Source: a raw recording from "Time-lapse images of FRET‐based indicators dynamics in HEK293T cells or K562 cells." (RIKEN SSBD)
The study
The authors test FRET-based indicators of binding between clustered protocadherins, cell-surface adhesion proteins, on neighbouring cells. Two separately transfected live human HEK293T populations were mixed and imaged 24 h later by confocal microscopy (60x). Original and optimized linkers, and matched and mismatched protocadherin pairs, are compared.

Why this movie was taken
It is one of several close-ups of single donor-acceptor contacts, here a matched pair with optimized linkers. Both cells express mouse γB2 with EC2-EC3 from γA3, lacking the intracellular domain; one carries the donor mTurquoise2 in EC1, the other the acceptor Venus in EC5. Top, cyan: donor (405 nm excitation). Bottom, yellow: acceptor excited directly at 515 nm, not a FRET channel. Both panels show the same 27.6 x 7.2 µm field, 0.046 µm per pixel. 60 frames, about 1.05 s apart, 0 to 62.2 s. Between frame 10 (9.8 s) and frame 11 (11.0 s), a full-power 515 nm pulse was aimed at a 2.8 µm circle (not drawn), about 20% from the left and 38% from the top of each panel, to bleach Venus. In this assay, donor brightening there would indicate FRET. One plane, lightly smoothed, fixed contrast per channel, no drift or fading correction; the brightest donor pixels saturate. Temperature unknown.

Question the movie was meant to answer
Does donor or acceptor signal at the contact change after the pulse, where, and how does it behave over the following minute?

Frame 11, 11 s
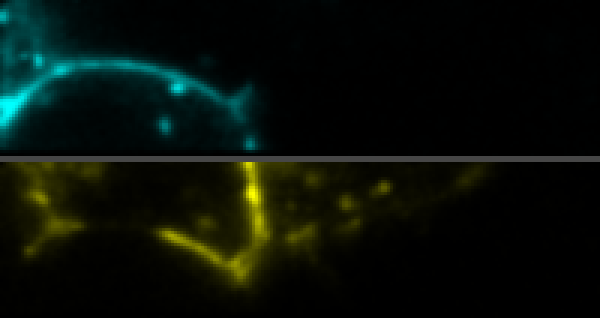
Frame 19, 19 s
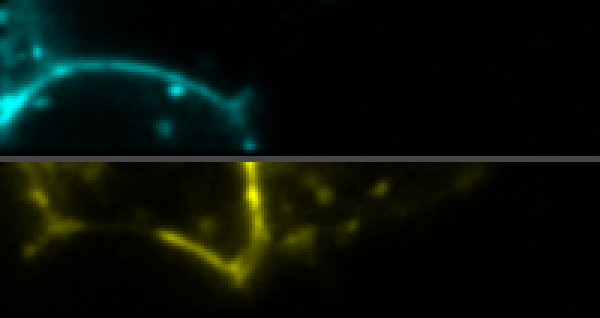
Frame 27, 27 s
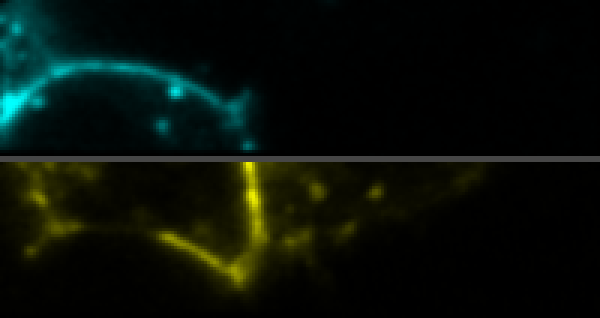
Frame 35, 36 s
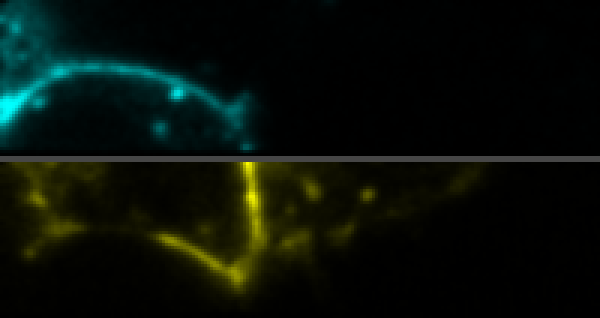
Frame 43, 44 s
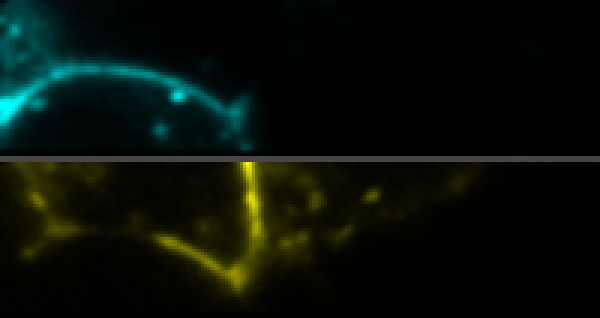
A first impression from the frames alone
Acceptor protocadherin without its intracellular domain barely exchanges at the contact for 51 s. Seen: the Venus gap stays about 3.5 µm long, its far-flank edge stays sharp, and the contact signal stays near a tenth of the original. The notes' edge limit gives roughly 0.002 µm²/s or less for most of the protein, about fifty times below a typical free membrane value. Established from other work: trans pairs with cis contacts can build zipper-like lattices. Inference: the extracellular domains alone may be enough to immobilise the acceptor, since direct anchoring through its own cytoplasmic tail is impossible here.

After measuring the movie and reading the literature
Tail-less protocadherin stays put at cell contacts
After a stretch of fluorescent, tail-less adhesion protein was bleached at a contact between two cells, most of it was not replaced within 50 seconds, and the same happened at two contacts where the partner proteins are not expected to bind each other.

The tests that would settle the cause are missing: no bright contact-free membrane was bleached, and there is no cis mutant, trans-dead mutant or full-length protein to compare. The one control in the dataset, contacts between mismatched proteins, went against the first reader's link to pairing.

The persistent gap is real. After the pulse, the bleached stretch stayed 3.5-3.7 µm wide and its two edges did not blur. Spreading the real profile by simulation shows that 0.002 µm²/s would widen the edges and 0.1 would half refill the gap. Smoothing and averaging blur edges, so they could not have made this. The claim that signal stays near a tenth is too strong: it nearly doubles, 0.10 to 0.19 after fade correction. Scaled to a freely diffusing pool, about a quarter of the acceptor in this movie may be mobile, more if that pool is slow, and its flanks dim 11% more than distant regions, as exchange would cause. Some of the rise is a vesicle-like patch, and some is a fast early rise that may be Venus photoswitching. Off-contact haze recovers in the same circle, so recovery can be seen.

The gap also persists in all five other movies opened: three matched and two mismatched, 6 of 6 contacts in total. Mobile fractions overlap: 0.06-0.29 matched, 0.02-0.11 mismatched. Three of twelve edges widen slightly and one could not be fitted, so no single diffusion limit covers all movies. Two mismatched contacts suggest, but cannot prove, that donor-acceptor pairing is unnecessary. They come from one day, are thick and folded, and could hide acceptor-acceptor contacts. One of them shows a small donor rise (6.7%) near the weakest matched one (9.3%), although its flanks brighten too.

Anchoring through the deleted cytoplasmic region is ruled out by the construct. What holds the protein is untested: ectodomain assembly, crowding and generic trapping all remain.

The source paper (PMC8593154) plots Venus over time for related pairs according to its Fig 2d caption, without discussing exchange in the text read. The nearest paper opened, PMC11830823, shows tail-less γB4 forming an ordered zigzag at HEK293 contacts by electron microscopy, with no FRAP found. LI-cadherin is mobile at HEK293 contacts, and E-cadherin becomes more mobile without its tail. What is left as new is only the live mobility estimate. It is a one-minute by-product of a FRET assay in overexpressing cells. Bleaching free membrane and a cis-interface mutant would be the next step.

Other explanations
(1) Matched trans pairing plus cis contacts builds an immobilising lattice (first reader): 25%. For: matched FRET 0.085-0.257; γB4-ΔIC forms ordered arrays at HEK293 interfaces (PMC11830823). Against: 2 of 2 mismatched contacts are equally still; replacing EC5, the domain carrying Venus here, disrupted the γB4 pattern. Viable if mismatched contacts hide acceptor-acceptor pairs. 
(2) Generic membrane barrier, trapping, or depleted reservoir, with no ectodomain binding: 20%. For: E-cadherin lacking EC1 and tail keeps a 31% immobile fraction at junctions (PMC4728362); flanks fell to 0.74-0.84 right after the pulse, so bleaching or fast loss extended beyond the circle. Against: the immobile part here is larger; LI-cadherin recovers fully at HEK293 contacts with D 0.124 (PMC3478510), and that D would lift the centre to about 0.55. Free membrane untested. 
(3) Technical (dead cells, repeated frames, display, fade): 5%. Against: vesicles and contact move, frames differ, haze recovers. The quick 0.10-to-0.13 rise in all six movies resembles reversible Venus photoswitching (inference; general effect in PMC4169462).

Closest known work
Nearest: PMC11830823 (opened): γB4 lacking its intracellular domain forms an ordered, stable zigzag at HEK293 contacts; full length does not. Same idea that tail-less ectodomains order themselves; differs in isoform and method (electron microscopy; no match for FRAP, photobleach, mobil). PMC8593154 (opened): same assay and constructs, Venus time course plotted, mobility not discussed. Left as new: a mobility estimate for a tail-less clustered protocadherin at live contacts, including mismatched ones. PMC8901172 (opened): describes the cis/trans zipper and cites liposome tomography (Brasch 2019, not opened). PMC3478510 (opened): LI-cadherin is mobile at HEK293 contacts, D 0.124; opposite behaviour. PMC4728362 (opened): E-cadherin losing its tail drops to the non-functional immobile level; opposite. PMC4660814, PMC10544333 (searched inside for FRAP/mobility): no match. PMC4169462 (opened): photoswitching in FRAP.

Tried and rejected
Measurements against a frozen contact: of 12 single edges, 3 widened: other2 left (D 0.0041, last bins, beside a branch point), other3 right (0.0012), other8 left (0.0018); other7 right could not be fitted; the other 8 did not widen appreciably. My earlier general limit of 0.001 µm²/s is therefore withdrawn; it applies to main's edges. The two-edge fit for other7 gave D 0.0033, but its left edge did not widen; this contact is folded and drifts about 2 px each way. Earlier '90% immobile' is withdrawn: it used centre rise without scaling. 
Processing: the 0.8-px smoothing, 5-frame averaging and band averaging blur edges, so cannot create a sharp persistent gap; residual drift would also blur. Fade correction changes main's result (0.23 vs 0.29). One confocal plane cannot show reservoir or exchange above and below. Display black level sits at zero, so a faint floor may be clipped or offset, but no ridge value in the gap is zero; saturation in the circles is 0-0.1% of acceptor pixels. Six close-ups are an excerpt, not a random sample. 
Acceptor limb in other8 as free-membrane control: no recovery, but too dim (4-8 grey levels) and donor-positive. Not opened because of the five-movie limit: 190330_04 and γB2 190417_05.

